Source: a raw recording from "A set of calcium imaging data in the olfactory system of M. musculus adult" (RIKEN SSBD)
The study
In vivo two-photon GCaMP imaging at several levels of the adult mouse olfactory system, comparing activity during nasal airflow (natural breathing, artificial sniffing or continuous flow) and during odors at several dilutions.

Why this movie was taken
It is one of repeated trials at different airflow rates in one olfactory bulb field (anterior2); this is rate 100 (probably mL/min), trial 3. GCaMP (variant not recorded) reports calcium in sensory neuron axon terminals in glomeruli. Both panels show the same 509 x 509 µm field, 1.99 µm per pixel. Left: fluorescence in gray. Right: dF/F against the mean of 0-9 s; black no change, red +12%, yellow +32%, white +60% or more, blue -10%, cyan -20%. 104 frames, 0.429 s apart, 0.0 to 44.2 s. Stimulus times are not recorded; onset near 13 s is inferred from sampled trials of the series, and offset is unknown. Frames are a 3-frame running mean, with no motion or bleaching correction and no detector offset subtraction. The scan is too slow to resolve sniffs; fast flicker or banding may be aliasing. The recording was not chosen for its content and may be uneventful.

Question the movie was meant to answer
Does nasal airflow at this rate change calcium in the sensory axon terminals, and if so where and when?

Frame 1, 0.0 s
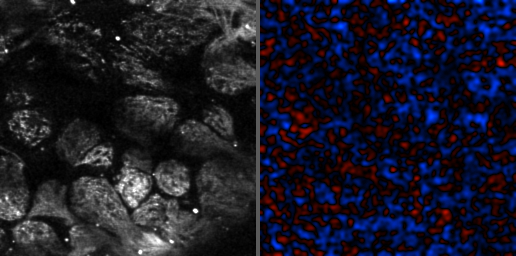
The olfactory sensory neurons in the nose send their axons to the bulb, where axons carrying the same odorant receptor converge into glomeruli and release glutamate onto mitral, tufted and periglomerular cells. GCaMP sits in those axons, so it reports the calcium that enters the terminals when spikes arrive. Here the terminals fill roughly a dozen or more rounded glomeruli, about 70-120 µm across, while streaky fibres between and beside them are probably axon bundles of the olfactory nerve layer. The dark gaps probably hold unlabelled periglomerular cells and vessels.

Work elsewhere shows that many sensory neurons respond to air pressure as well as odorants, apparently through the same cAMP cascade, so airflow alone might drive some glomeruli. Since each glomerulus represents one receptor type, a real response should fill whole glomeruli and respect their borders.

For now the terminals are near baseline: small rises and dips are mixed across glomeruli and gaps alike, as expected from noise. A few broader dips, including over a large glomerulus beside the fibre bundles, may be slow drift in resting calcium or slight tissue movement. Brightness differences between glomeruli reflect indicator level and axon density as well as resting calcium, so they do not rank activity.

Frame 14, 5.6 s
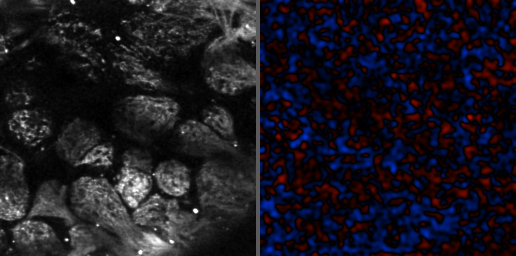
The sensory axon terminals stay at rest through these first 5.6 s: no glomerulus fills with a sustained calcium rise, and the terminals keep the same brightness and texture. The small deviations change from one moment to the next. Several form shallow bands running across glomeruli and the gaps between them, including a dip over the lower central glomeruli around 1.7 s that soon fades. Input carried by one receptor type should stop at a glomerular border, so these bands more likely reflect slight pulse or breathing movement, or activity aliased by the slow scan.

The large glomerulus beside the fibre bundles, low at first, is patchily just above baseline by 4.7-5.6 s. That is probably small drift or movement, though weak spontaneous firing cannot be excluded. All this falls inside the reference window, so it mainly sets the noise level a real airflow response must exceed.

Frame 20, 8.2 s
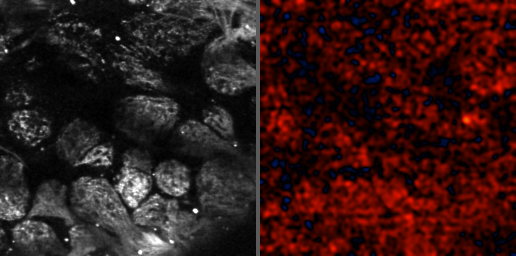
The sensory terminals share a weak, field-wide brightening here, and none shows input of its own. They stay in mixed noise through about 6.9 s, turn slightly positive at 7.3 s, then climb together at 7.7 and 8.2 s to an average of only about +3 to +6% in most glomeruli. Terminals of many receptor types rising together could reflect a shared drive, perhaps a stronger breath or sniff. However, bright and dim glomeruli brighten by nearly the same fraction and the gaps follow in step, whereas glomeruli in other work differ in how strongly airflow excites them [PMC13116878].

A small focus or brightness change therefore fits at least as well; unsubtracted detector offset mutes the rise in dim gaps. The glomeruli keep their shape and position, so sideways movement is an unlikely cause. The small hotspot by the paired glomeruli does not fill a glomerulus, so it is weak evidence for receptor-specific input.

This precedes the inferred 13 s onset, so it is probably not the airflow response. It also means the reference window is not wholly quiet.

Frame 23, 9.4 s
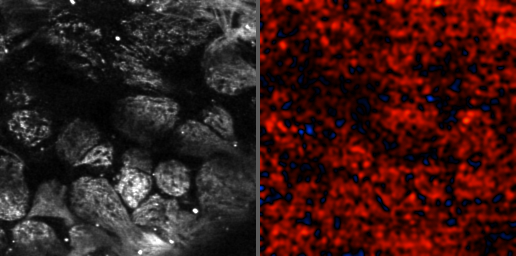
The sensory terminals hold the weak, shared rise rather than building on it. Most glomeruli average about +3 to +7% through 9.4 s, and the rise now also covers the upper fibre bundles. It has lasted nearly 2 s, longer than one mouse breath, so slow GCaMP decay, several breaths or a small focus or brightness change could each explain it.

The rise seems to follow anatomy a little better: from 8.6 s the oval central glomerulus and the smaller of the paired glomeruli are patchily raised, while the dark gap between them stays near or below baseline. That would fit calcium entering terminals, but the uncorrected offset flattens any rise in a gap, so the contrast is weak evidence.

The hotspot lies on the edge of that smaller glomerulus facing the oval one, and it weakens after 8.6 s. A small dip persists on the oval glomerulus's facing edge, as a tiny local displacement could produce, but the tissue as a whole moves sideways by only about 0.2 µm, too little to explain the shared rise. No receptor-specific response stands out.

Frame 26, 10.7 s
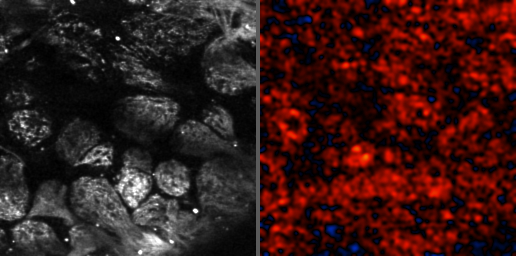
The sensory terminals may now begin to differ by glomerulus, though the shared rise still dominates. The crescent-shaped glomerulus is the clearest candidate: its axons climb from an average of about +6% at 9.4 s to about +10% by 10.3-10.7 s, while the dimmer glomerulus pressed against it averages only +2 to +3%. A rise that builds over about a second and largely stops at that border could mean calcium entering the terminals of one receptor type. Part of the contrast is optical, because the uncorrected offset shrinks the same change more in a dim glomerulus; only a few percent of the crescent's rise exceeds what its brightness predicts. The crescent stays in place, so movement is a weaker explanation.

The oval central glomerulus and smaller paired glomerulus remain modestly raised. The round punctate glomerulus shows a partial ring by 10.7 s, too new to interpret.

The band across the lower central glomeruli crosses their borders while tissue below falls back, so aliased breathing input or movement could explain it. This still precedes the inferred onset: any crescent input is probably spontaneous or breathing-linked.

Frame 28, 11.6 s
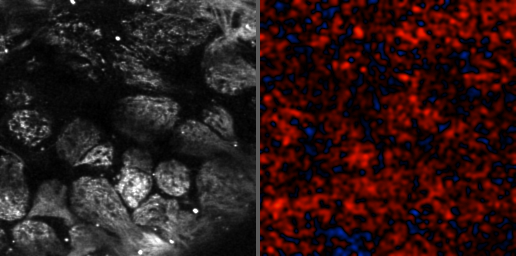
The sensory terminals are letting go of the weak rise. Calcium signal falls in most glomeruli from 10.7 to 11.6 s, so no lasting response has formed. The crescent-shaped glomerulus drops from an average of about +10% to +6%, but still stands slightly above its dimmer neighbour. If its axons did take in calcium, a decline over about a second fits less spiking, with calcium being cleared and GCaMP unbinding it. Because the crescent fades along with its surroundings, a shared change in brightness or focus probably accounts for much of its peak.

The ring in the round punctate glomerulus breaks into patches, and the paired glomeruli lose much of their rise, so neither supports a separate receptor-specific response. The oval central glomerulus stays patchily raised, at about +4%.

Along the lower edge, one glomerulus and the tissue beside it have already returned to about 1% below baseline while a raised band above crosses several glomeruli. This is an earlier loss of the shared rise rather than a strong dip, and slight movement or aliased breathing explains the pattern better than receptor-specific inhibition.

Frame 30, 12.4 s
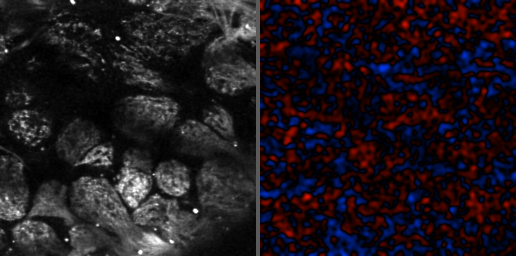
The sensory terminals have now lost the shared rise. Between 11.6 and 12.4 s most glomeruli, fibre bundles and gaps return to mixed noise around baseline, with most of the fall coming after 12.0 s. A drop this broad fits the end of a shared breathing-linked input, but a slight focus or brightness change could also lower everything together.

The crescent-shaped glomerulus fades with the rest. Its terminals average only about +2% by 12.4 s, a trace above the dimmer glomerulus against it, which is back at baseline. A little residual calcium in one receptor type's axons is possible, but a difference this small is close to noise and cannot establish separate input. The oval central glomerulus is only patchily raised.

Shallow dips cross the large glomerulus beside the fibre bundles, the fibres and the lower-edge tissue. Because the reference includes the rise from 7.7 s, they need not mean inhibition. No lasting airflow response has appeared.

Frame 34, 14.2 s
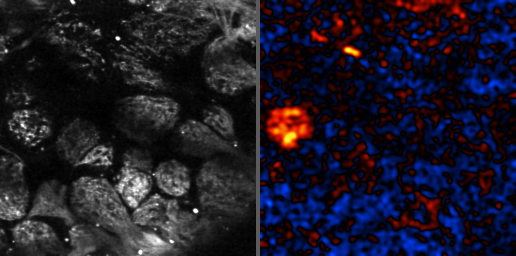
The sensory axons of one receptor type now take up calcium strongly, the first clear glomerulus-specific response of the trial. The round punctate glomerulus is near noise at 13.3 s, shows a broken ring and a brighter lower spot at 13.7 s, and by 14.2 s is raised throughout, averaging about +14%. The rise stops at its border, and its terminals brighten in place while the small glomerulus next to it stays quiet, so movement or a brightness change is a poor explanation. More spikes arriving in these converging axons fits best.

The timing matches the inferred onset near 13 s, and in repeat trials of this field, from rate 50 to 300, the same glomerulus starts rising at this moment. Airflow is therefore the probable trigger; whether pressure or trace odor excites these neurons cannot be told here. A short, thin focus among the upper fibres climbs in step to about +22%, perhaps part of another responsive glomerulus or bundle, and tissue along the upper edge begins to rise.

Most other terminals do not join, and many lower glomeruli sit slightly below the reference, which includes the earlier shared rise, so this need not be inhibition.

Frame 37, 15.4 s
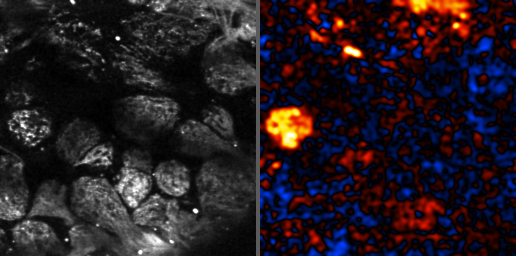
The airflow-linked response grows and recruits more receptor types. The round punctate glomerulus climbs steeply to a peak average of about +30% at 15.0 s, then already eases to about +28% by 15.4 s. Repeated spiking in its axons is driving calcium in close to as fast as it is cleared, although slow GCaMP decay helps hold the signal up.

Terminals along the upper edge rise more slowly and are still climbing at 15.4 s, at about +20% over a broad patch cut off by the field, probably part of another glomerulus. The focus among the upper fibres reaches the top of the scale. The crescent-shaped glomerulus responds far more weakly, about +5%, and its dimmer neighbour does not, which fits separate input to it. A lower glomerulus fills from a broken ring to about +3%, but its rise spreads into nearby tissue, so it is less certain.

Most terminals remain near noise. The large glomerulus beside the fibre bundles holds a shallow dip, and one lower-edge structure starts to fall; drift or movement could explain these as well as reduced input.

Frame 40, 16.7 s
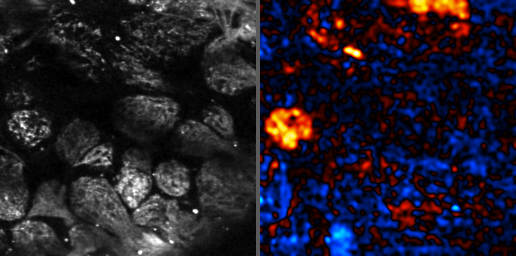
The strongest axon inputs stay active but begin to diverge, while the weaker ones fade. The round punctate glomerulus loses about a quarter of its peak, falling from +30% at 15.0 s to about +22%, with small gaps opening inside it. Its terminals are probably still receiving spikes, with adaptation reducing the drive. The upper-edge patch instead edges up to about +22%, and a curved patch of fibres near the thin focus remains raised; the focus itself eases. The crescent-shaped glomerulus falls back to noise.

The lower glomerulus weakens too, but its remaining rise draws back toward its own borders, which somewhat favours receptor-specific input.

Slight tissue movement is now more likely: the field shifts by a few tenths of a micrometre, the rounded glomerulus above that one dips across its upper part while its lower rim rises, and a bright punctum nearby falls.

The dip over one lower-edge glomerulus deepens to about −12% and follows that structure's outline. Repeat trials show the same structure dimming soon after airflow starts, so the dip belongs to the airflow period; less spiking or presynaptic inhibition could cause it, though a flow-linked focus change is not excluded.

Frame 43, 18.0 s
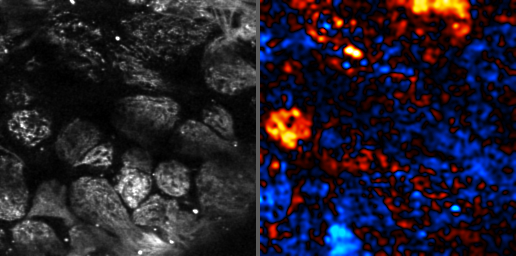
The strongly driven sensory axons keep receiving input nearly 4 s after the response began, but they follow different courses. The round punctate glomerulus averages about +19%, more than a third below its peak, with its inner gap widening. The upper-edge patch meanwhile climbs to about +27%, and the thin fibre focus holds above +40%. A decline in one territory while the others rise or hold fits adaptation in that receptor type's neurons better than weakening airflow, and continued spiking is needed to keep the others up.

The lower glomerulus loses its remaining rise by 17.6-18.0 s, so its input was brief or its signal partly movement. A weak raised band now runs from the gap below the crescent across neighbouring glomeruli, ignoring their borders, which argues against receptor-specific recruitment.

The lower-edge dip deepens to about −15% while the lower glomeruli near it fall only a few percent. Shallower dips also settle over the large glomerulus at the field edge below the punctate one. Resting sensory axons fire spontaneously, so their terminal calcium has room to fall as well as rise [PMC13116878]; reduced firing is plausible here. Small dips beside the fibre focus still suggest slight movement.

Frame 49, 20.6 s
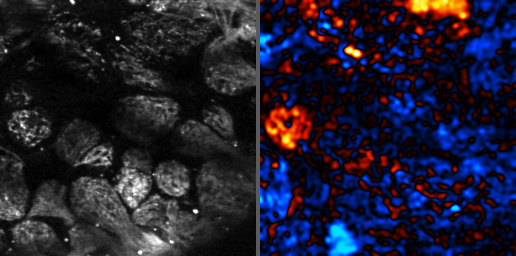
The strongly driven sensory axons are still receiving input more than 6 s after the response began, and the set of responders has not grown. The round punctate glomerulus sinks to about +13%, less than half of its peak, while the upper-edge patch holds near +27%; the thin fibre focus eases from above +40% to about +34%. A steep decline in the punctate glomerulus beside a steady upper-edge patch fits adaptation in that receptor type's neurons better than the end of airflow, which should lower all three.

The weak band below the crescent-shaped glomerulus shrinks, so it still gives no sign of receptor-specific recruitment.

Shallow dips of about 3 to 7% now better match anatomy: one covers the large glomerulus beside the fibre bundles, one part of the oval central glomerulus, and another the glomerulus at the field edge below the punctate one. The lower-edge dip reaches about −17%, with part of it at the limit of what the map can show. Their persistence argues against brief pulsation. Less spontaneous spiking or presynaptic inhibition could lower terminal calcium, most plausibly in the lower-edge structure; slow focus drift and the raised reference remain simpler explanations for the shallow dips.

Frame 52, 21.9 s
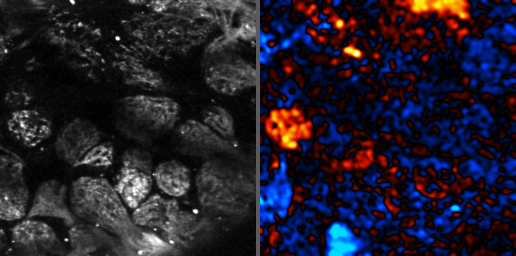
The strongly driven sensory axons keep receiving input about 8 s after the response began, with no sign that airflow has ended. The round punctate glomerulus partly recovers: its inner gap fills in from 21.0 s, and its average rises from about +13% to +16% by 21.9 s. That is still only about half of its peak, so adaptation remains likely, with fluctuating spike input on top of it. The upper-edge patch and thin fibre focus stay strongly raised, and a second small focus among the upper fibres climbs to about +30%, perhaps another axon bundle or part of a glomerulus.

The shallow dip on the oval central glomerulus eases a little. The lower-edge dip persists at about −18%, and another of about 7% remains in the lower part of the large glomerulus at the field edge below the punctate one; both lie within glomerular outlines, so reduced input is plausible, but focus drift is not excluded.

The rounded lower glomerulus still pairs a raised lower rim with an upper dip, which favours slight movement there. The weak rise at the crescent overlaps its lower edge and the gap, so it is not yet clear new recruitment.

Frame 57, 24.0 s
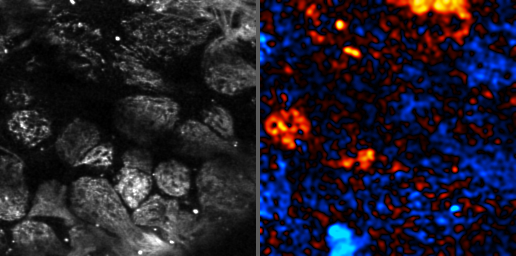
The main airflow-responsive axons stay active until about 23.6 s, then begin to lose calcium together, while the crescent-shaped glomerulus rejoins them. The round punctate glomerulus peaks again near +18% at 22.7 s and falls to about +12% by 24.0 s. The thin fibre focus drops from about +31% to +24% in the last half second, and the upper-edge patch slips from +29% to +25%. A joint fall at three separate sites is the first hint that airflow is ending or weakening.

The crescent strengthens from 22.3 s, and by 24.0 s its raised part averages about +15%, strongest at one end with a weaker tail along its lower edge, while its dimmer neighbour stays near noise. My last note leaned too far towards movement: renewed spiking in this receptor type's axons is now plausible. The rise is still lopsided and reaches the gap below, so a slight shift could add to it.

The dip in the glomerulus at the field edge below the punctate one eases slightly. Shallow dips remain on the large glomerulus beside the fibre bundles, while the lower-edge dip stays at about −17%.

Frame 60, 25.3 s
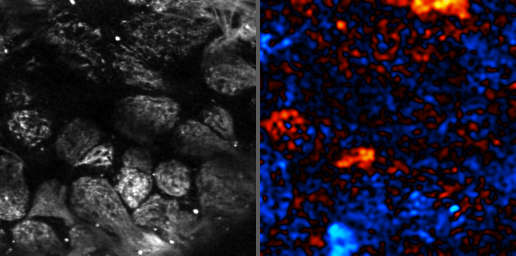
The strongly driven sensory axons now lose calcium together, the clearest sign that the airflow drive has ended. The round punctate glomerulus falls from about +12% to +5%, its lower part breaking up and its gaps widening. The thin fibre focus drops to a few percent by 25.3 s, the second small focus loses more than half of its signal, and the upper-edge patch declines more slowly, from +25% to +19%. Fewer spikes reaching these axons fits, with the different rates reflecting residual spiking or uneven clearance. In repeat trials at rates from 50 to 300 the same sites also fall at about 23-25.5 s, so airflow probably stopped near 23-24 s, roughly 10 s after it began; adaptation or a focus shift would not recur so punctually.

The crescent-shaped glomerulus does not join the decline. Its raised part holds near +15 to +17% and fills out along the crescent while the tail in the gap beside it shrinks, which strengthens the case for late, receptor-specific input with its own time course.

Shallow dips spread across the lower central glomeruli and ignore their borders, so drift is likelier than inhibition there. The lower-edge dip persists but eases to about −15%.

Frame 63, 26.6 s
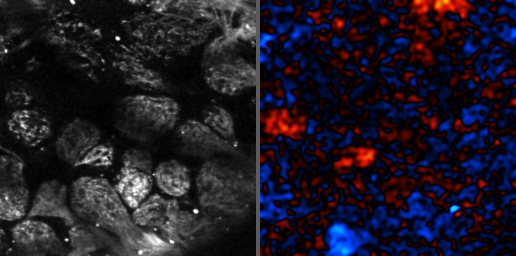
The airflow-responsive axons finish most of their decline, and only traces remain about 12 s after the response began. The round punctate glomerulus stops falling and holds at about +4 to +5%, a small residue that low-rate spiking, slow GCaMP decay or slight movement could each leave. The thin fibre focus is back near noise. The upper-edge patch falls fastest now, from +19% to about +11%, so its terminals lag the others by a second or two, through later spiking or slower clearance. The crescent-shaped glomerulus eases as well, its raised part from about +15% to +10%, still mostly within its borders, so its late input is probably weakening too.

The lower-edge dip lifts from about −15% to −11%. Its recovery as the excited glomeruli switch off fits calcium returning once an airflow-linked suppression is released, though a flow-linked focus change relaxing would look similar.

The shallow dips across the lower central glomeruli also begin to lift but stay just below baseline, in terminals and gaps together, which fits drift or focus better than released inhibition. The paired rise and dip at the nearby punctum still marks a small tissue displacement.

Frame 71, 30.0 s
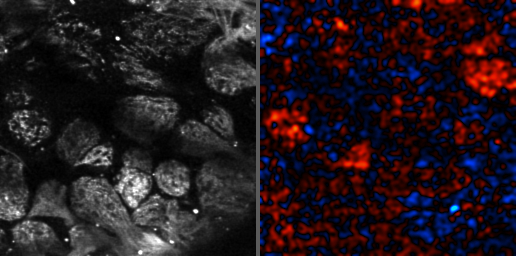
The sensory input changes hands: axons in one territory that was slightly below baseline during airflow now take up calcium as the early responders fade. In the large glomerulus beside the fibre bundles, terminals cross baseline near 27 s, brighten patchily from 27.9 s, then fill the lower, brighter lobe by 29.6 s, averaging about +9% at 30.0 s. The rise stops at that lobe's border, and a weaker patch above appears separate, so what I called one glomerulus may be two.

Spiking in one receptor type's axons fits best. In two of five other trials of this field the same territory also rises a few seconds after the early responders switch off, and in three it does not. That favours an off-response, rebound or delayed response that varies between trials over a chance breath.

The upper-edge patch shrinks to about +5%, the round punctate glomerulus stays at +4 to +6%, and the crescent eases to about +7%, leaving only weak residual signal.

The lower-edge dip disappears by 29.6 s, ruling out bleaching as its main cause. The displaced punctum persists, so that sideways shift alone does not explain the dip; released suppression fits, and a reversible focus change remains possible.

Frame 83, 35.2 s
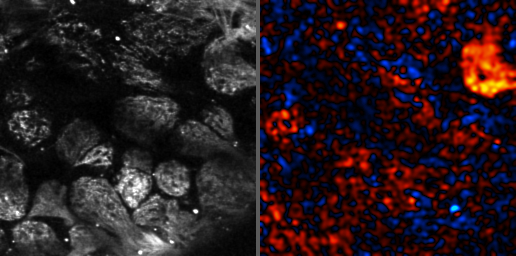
The sensory axons of the late-responding territory beside the fibre bundles keep gaining calcium while the early responders stay weak. The lower lobe averages about +9% at 30.0 s, and the upper patch reaches a similar level by 31.3 s. The two join by about 32 s, although a strip between them stays lower. Both then climb more slowly before the lower lobe quickens, reaching about +19% at 35.2 s against +13% above, strongest along the lower rim. Joint filling fits one glomerulus, but the persisting strip and unequal pace still allow two. The sharp outer border favours receptor-specific axons over a shared focus change, although the small hole inside from 34.3 s could mean slight movement or an unresponsive structure.

A rise lasting about 7 s outlasts a single breath or GCaMP's rise time, so spiking probably continues and strengthens. A rebound or off-response after airflow, or slowly accumulating trace odor, could drive it.

The crescent fluctuates between about +6 and +10%, and the round punctate glomerulus rises briefly to about +8% near 31 s before thinning to a ring near +4%, so only weak drive remains. The oval central glomerulus rises only briefly near 32.6 s, too weakly to count as recruitment.

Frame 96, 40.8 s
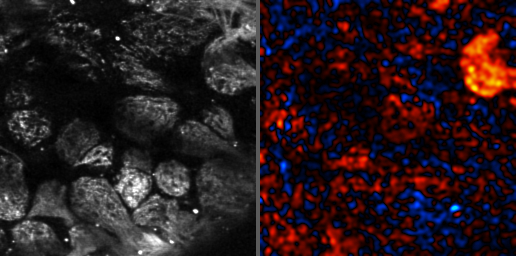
The late-responding territory beside the fibre bundles stops gaining calcium and settles into a plateau. Axons in its lower lobe peak at an average of about +23% at 36.0 s, then ease to about +18% by 40.8 s as the lower rim loses its lead; the upper patch peaks slightly later and lower, near +17%, and eases to about +13%. The signal has now lasted over 10 s, so spiking probably continues while calcium entry nearly balances clearance. The small hole inside closes by 36.9 s, so it was more likely noise or movement than an unresponsive structure.

The crescent briefly revives: it sinks to about +4% at 37.3-37.8 s, then fills along its length to about +10% at 39.5 s while the dimmer glomerulus beside it stays at baseline, before easing to +6%. That suggests weak, fluctuating input to this receptor type, perhaps breathing-linked. The round punctate glomerulus gains only about 3% alongside it, little more than noise.

A band crossing the lower central glomeruli from 39.1 s ignores their borders, favouring movement or aliasing. The oval central glomerulus rises only faintly at 40.8 s.

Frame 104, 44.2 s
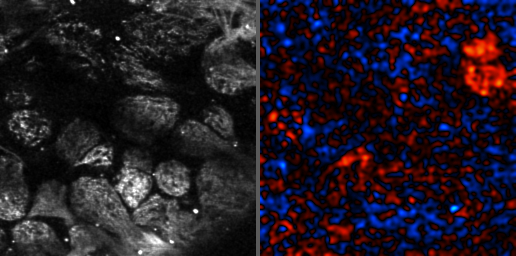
The sensory axons of the late-responding territory beside the fibre bundles now lose calcium. The lower lobe holds near +17 to +18% through 41.6 s, eases to about +13% by 42.9 s, then falls to about +9% by 44.2 s, still above baseline. Falling spike input, with calcium cleared from the terminals, fits best; nearby tissue also dips slightly, so a small focus or brightness change may contribute.

As the signal falls, the strip between the upper patch and lower lobe darkens again, much as the two were separate during the rise. The lower lobe has lost more than half of its peak while the upper patch, at about +10%, has lost roughly a third. They may be two adjacent glomeruli with their own time courses, or one with a sparsely innervated middle.

The crescent-shaped glomerulus stays patchily raised at about +7%, the oval central one loses its faint rise, and the round punctate one keeps only scattered signal.

Over the trial, a few receptor types probably responded to airflow from about 14 s, at least one lower-edge structure dimmed during it, most did not respond, and one territory answered after the early responders had switched off. Without recorded stimulus times, that late trigger stays unproven.

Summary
Olfactory sensory neurons that share a receptor type converge their axons onto glomeruli, and GCaMP there reports calcium entering the terminals as spikes arrive. Percentages here are whole-structure averages. From 0 to about 7 s the terminals stayed near noise. A weak rise of about +5%, nearly the same fraction in bright and dim glomeruli and also in gaps, ran from 7.7 to about 12 s; a focus or brightness change explains it at least as well as breathing-linked input.

From 13.7 s the round punctate glomerulus and a thin focus among the upper fibres rose strongly, followed by an upper-edge patch. The punctate glomerulus peaked near +30% at 15.0 s and had lost more than half of that by 20.6 s, as adaptation would do, while the upper-edge patch climbed to about +27% and held. All three fell together from about 23.6 s. The crescent-shaped glomerulus responded weakly near 15 s, rose again from about 22 s to a peak near 25 s, and stayed weakly raised to the end; its dimmer neighbour stayed quiet. One lower-edge structure dimmed to about −18% from 15.4 s and recovered by 29.6 s.

The large glomerulus beside the fibre bundles, or two adjacent ones, answered late: it rose from about 27.9 s, peaked near 36 s at about +23% in its lower lobe, and was falling but still raised at 44.2 s. Most other terminals showed no sustained response.

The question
Probably yes, in a few glomeruli. Compare the mixed noise at 0.0 s and the diffuse rise at 11.6 s with 18.0 s, where the round punctate glomerulus and upper-edge patch are strongly raised. These responses begin at 13.7-14.6 s, near the inferred onset, and respect glomerular borders where these are visible. Five other trials of this field, at rates 50 to 300, show the same sites rising at the same time and falling at about 23-25.5 s, so airflow probably ran for roughly 10 s and is the probable cause. At 25.3 s the crescent is active while the punctate glomerulus has declined, and at 44.2 s the late territory dominates. Without recorded stimulus times or a no-flow control, the recordings cannot prove the cause or separate pressure from trace odor.

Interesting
1. The late territory rises about 14 s after the first responders and 3-4 s after they begin to switch off. It does so in two of the five other trials but not in the other three, so a chance event is less likely than a variable off-response, rebound or delayed response. I am confident of the rise, but not of its cause. Varying airflow duration with recorded valve times, and comparing filtered with odorized air, would separate these. Its upper and lower parts rise and fade at different rates; an image stack or receptor-specific labelling would show whether they are two glomeruli.

2. The punctate glomerulus fades during airflow while the upper-edge patch climbs and the crescent joins late. Receptor types may differ in adaptation and in how fast airflow recruits them. I am fairly confident of the different time courses. At rate 300 the punctate glomerulus declined far less and the crescent rose early, so drive strength matters; graded flow steps would test it.

3. The lower-edge dip follows a glomerular outline and recurs in every compared trial with similar timing, while neighbours change little here. That favours airflow-linked suppression: less spontaneous firing, or presynaptic inhibition through GABA-B or D2 receptors, which other work considers a way to suppress these terminals [PMC7335155]. My confidence is moderate, because airflow could also shift focus reproducibly. A calcium-insensitive second fluorophore would expose focus change; blocking GABA-B receptors would test inhibition.

